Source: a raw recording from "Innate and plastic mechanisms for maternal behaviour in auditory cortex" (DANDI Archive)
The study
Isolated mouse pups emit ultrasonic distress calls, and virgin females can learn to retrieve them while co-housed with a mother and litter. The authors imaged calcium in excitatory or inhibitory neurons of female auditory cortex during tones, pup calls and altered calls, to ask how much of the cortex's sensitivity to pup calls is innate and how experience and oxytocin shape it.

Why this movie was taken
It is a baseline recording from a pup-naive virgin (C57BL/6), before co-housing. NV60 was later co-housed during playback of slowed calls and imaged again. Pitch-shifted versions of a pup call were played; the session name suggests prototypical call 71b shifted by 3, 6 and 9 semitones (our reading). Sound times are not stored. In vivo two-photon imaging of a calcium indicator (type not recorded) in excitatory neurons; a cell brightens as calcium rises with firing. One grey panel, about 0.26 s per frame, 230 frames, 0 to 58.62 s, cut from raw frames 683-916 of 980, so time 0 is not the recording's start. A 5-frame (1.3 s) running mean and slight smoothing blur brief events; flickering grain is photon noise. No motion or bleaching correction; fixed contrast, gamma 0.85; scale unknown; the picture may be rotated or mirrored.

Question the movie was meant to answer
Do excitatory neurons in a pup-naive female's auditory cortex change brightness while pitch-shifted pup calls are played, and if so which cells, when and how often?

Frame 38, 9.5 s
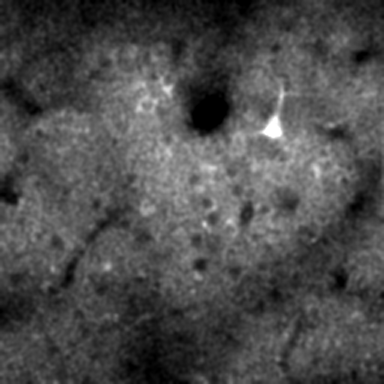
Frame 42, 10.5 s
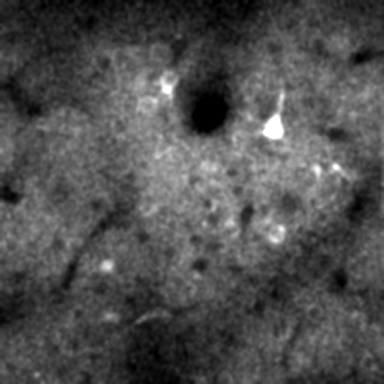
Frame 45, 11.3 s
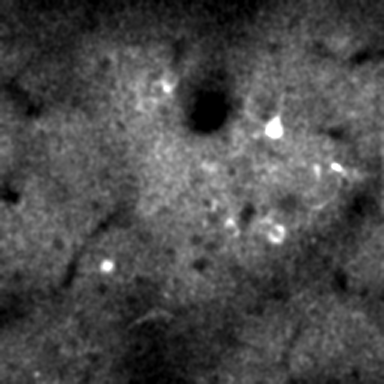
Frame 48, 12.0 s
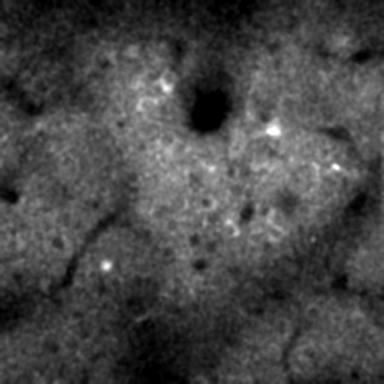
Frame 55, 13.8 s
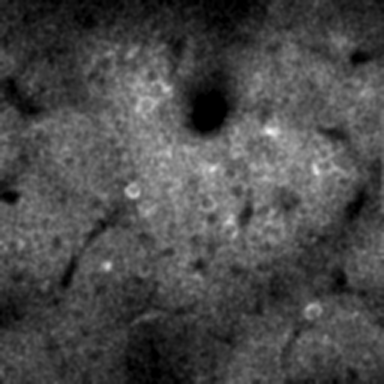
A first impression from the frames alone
Fixed firing order: the pyramidal neuron leads the ring-shaped neuron by a fraction of a second in every strong round. In the rounds near 10, 20, 40 and 50 s the pyramidal soma rises first and the ring-shaped soma about 0.4-0.8 s later, whichever of the two is stronger. This is much longer than a monosynaptic delay. It would suit an onset-type cell paired with a cell driven by a later syllable, by sound offset or by slow recurrent excitation (inference). A stable order in a pup-naive female would mean the local circuit already lays a call out over time. The 1.3 s mean and clipping limit the accuracy of the delay but do not easily reverse the order.

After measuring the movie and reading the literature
One neuron rises before another each round
In a mouse that had never met pups, one auditory-cortex neuron reached half of its brightening about 0.3-0.8 s before another in four of four strong rounds, but in at least one round the two began together, so a true firing sequence is unproven.

What cannot be done comes first. Sound times, unsmoothed frames and the rest of this recording are not available, so nothing here shows what drives either cell or whether they are connected. The test for a separate, later onset of the ring cell supports it clearly in one of four rounds.

What is seen: two neurons beside a large vessel in one pup-naive female brighten in strong rounds spaced by about 10.24 s or a multiple of it. In four of four, the ring-shaped neuron reaches half of its rise after the pyramidal one, by 0.33 to 0.75 s on pixels that never saturate. All 96 combinations of mask, neuropil treatment and threshold keep that sign. Image motion is at most 0.6 px. The 1.3 s running mean blurs both cells equally; it can hide onset gaps but cannot by itself create this order. The excerpt limits the count to four rounds of one pair chosen after viewing; four out of four has a chance of 1/16.

What fails: 'the pyramidal cell rises first in every round'. By a 3-SD criterion the two start within one frame in three of four rounds, and the ring cell already shows a weak signal in those three during the first two frames of the pyramidal rise. In those rounds a shared onset with slower or longer ring activity fits about as well as a later onset. Only at 51 s is the ring silent for two to three frames. Nor can I say that the lag is fixed or varies: its size at 10 s changes from 1.3 to 2.9 frames with the pixels used.

The most likely account is ordinary diversity of response time course under a common, probably sound-driven, input, with slow indicator rise as the main rival. A circuit sequence that lays a call out over time is untested and is not favoured by the nearly shared onsets.

The effect does not generalise readily. In other naive females hearing pitch-shifted calls, 0 of 34 cell pairs in NV43 and 6 of 35 in NV115 kept a fixed order, without correction; the same pair could not be found in this mouse's later movie.

The source paper could not be opened, so its figures are unchecked. The nearest paper opened, PMC13725235, already shows early and offset responses, often in one auditory cortical neuron. What is left as new is one pair in one naive animal. Raw frames aligned to sound times, with call length varied, would decide.

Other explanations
1. Indicator or cell kinetics: shared onset, slower ring rise. FOR: tied-onset fits as good or nearly so in 3 of 4 rounds; weak early ring signal in 3 of 4. AGAINST: 51 s (error 1547 tied, 556 free); best tied rise times run from 0.2 to 16 frames across rounds, which one fixed indicator kinetics would not give. About 0.2.
2. Clipping, threshold or amplitude. FOR: pyramidal core clips at 10 and 41 s; lag size at 10 s is mask-dependent; in most masks 10 s or 20 s is shortest and at 20 s the pyramid is weak and ring strong, as a threshold effect would give. AGAINST: positive on never-clipped pixels at 25-75% of peak; the longest lag is at 51 s, also weak pyramid and strong ring. My earlier argument that the 10 s round contradicts a threshold effect is withdrawn. About 0.05.
3. Running mean, neuropil, motion. The 5-frame mean is symmetric and equal for both cells, so it blurs onsets but cannot create the half-rise order alone; neuropil subtraction keeps it; motion <=0.6 px. About 0.03.
4. Chance order in a pair picked after viewing. FOR: p=1/16; 0 of 34 pairs in NV43. AGAINST: lags of the same sign in every mask. About 0.05.
5. Circuit sequence or slow recurrent excitation laying the call out. FOR: order. AGAINST: nothing here tests connection; onsets nearly shared in 3 of 4 rounds by the 3-SD criterion. About 0.07.

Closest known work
Nearest opened: PMC13725235 (passages). Mouse auditory cortex, two-photon and electrophysiology; offset responses are common and often combined with onset or sustained responses in one neuron. Same: different early/late balance between cells. Differs: timed 500 ms sounds, populations. Left as new: only one pair in one pup-naive female hearing what appear to be pitch-shifted calls, without sound times.
PMC8057817 (passages): neighbouring mouse auditory cortex cells active only at onset or only at offset, OFF dynamics modelled as recurrent. Differs: ramped tones and noise, known timing.
PMC5830453 (passages): USV-tagged cells in naive females and mothers, spike latencies; no late surge in passages seen.
PMC4073926 (passages): rat A1 responses to USVs; no paired order in passages seen.
PMC8387235 (passages): same co-housing paradigm; responses averaged over a 1 s call.
PMC11538960 (abstract only): USV responses in young mice.

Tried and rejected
Wrong first ROIs, offset by panel header. First event detector too strict to find pairs; replaced by a cycle-locked one, whose main-movie half-rise lags for this pair are 3.1, 1.3, 2.1, 2.3 frames: same order, but the largest lag at 10 s, unlike a check, because it uses clipped pixels. The claim that the lag more than doubles was dropped for that reason. 0 s round excluded (onset precedes the clip), 31 s round excluded (weak pyramid). Global alignment to rec_15981153 rejected. The two NV84 movies were not opened.

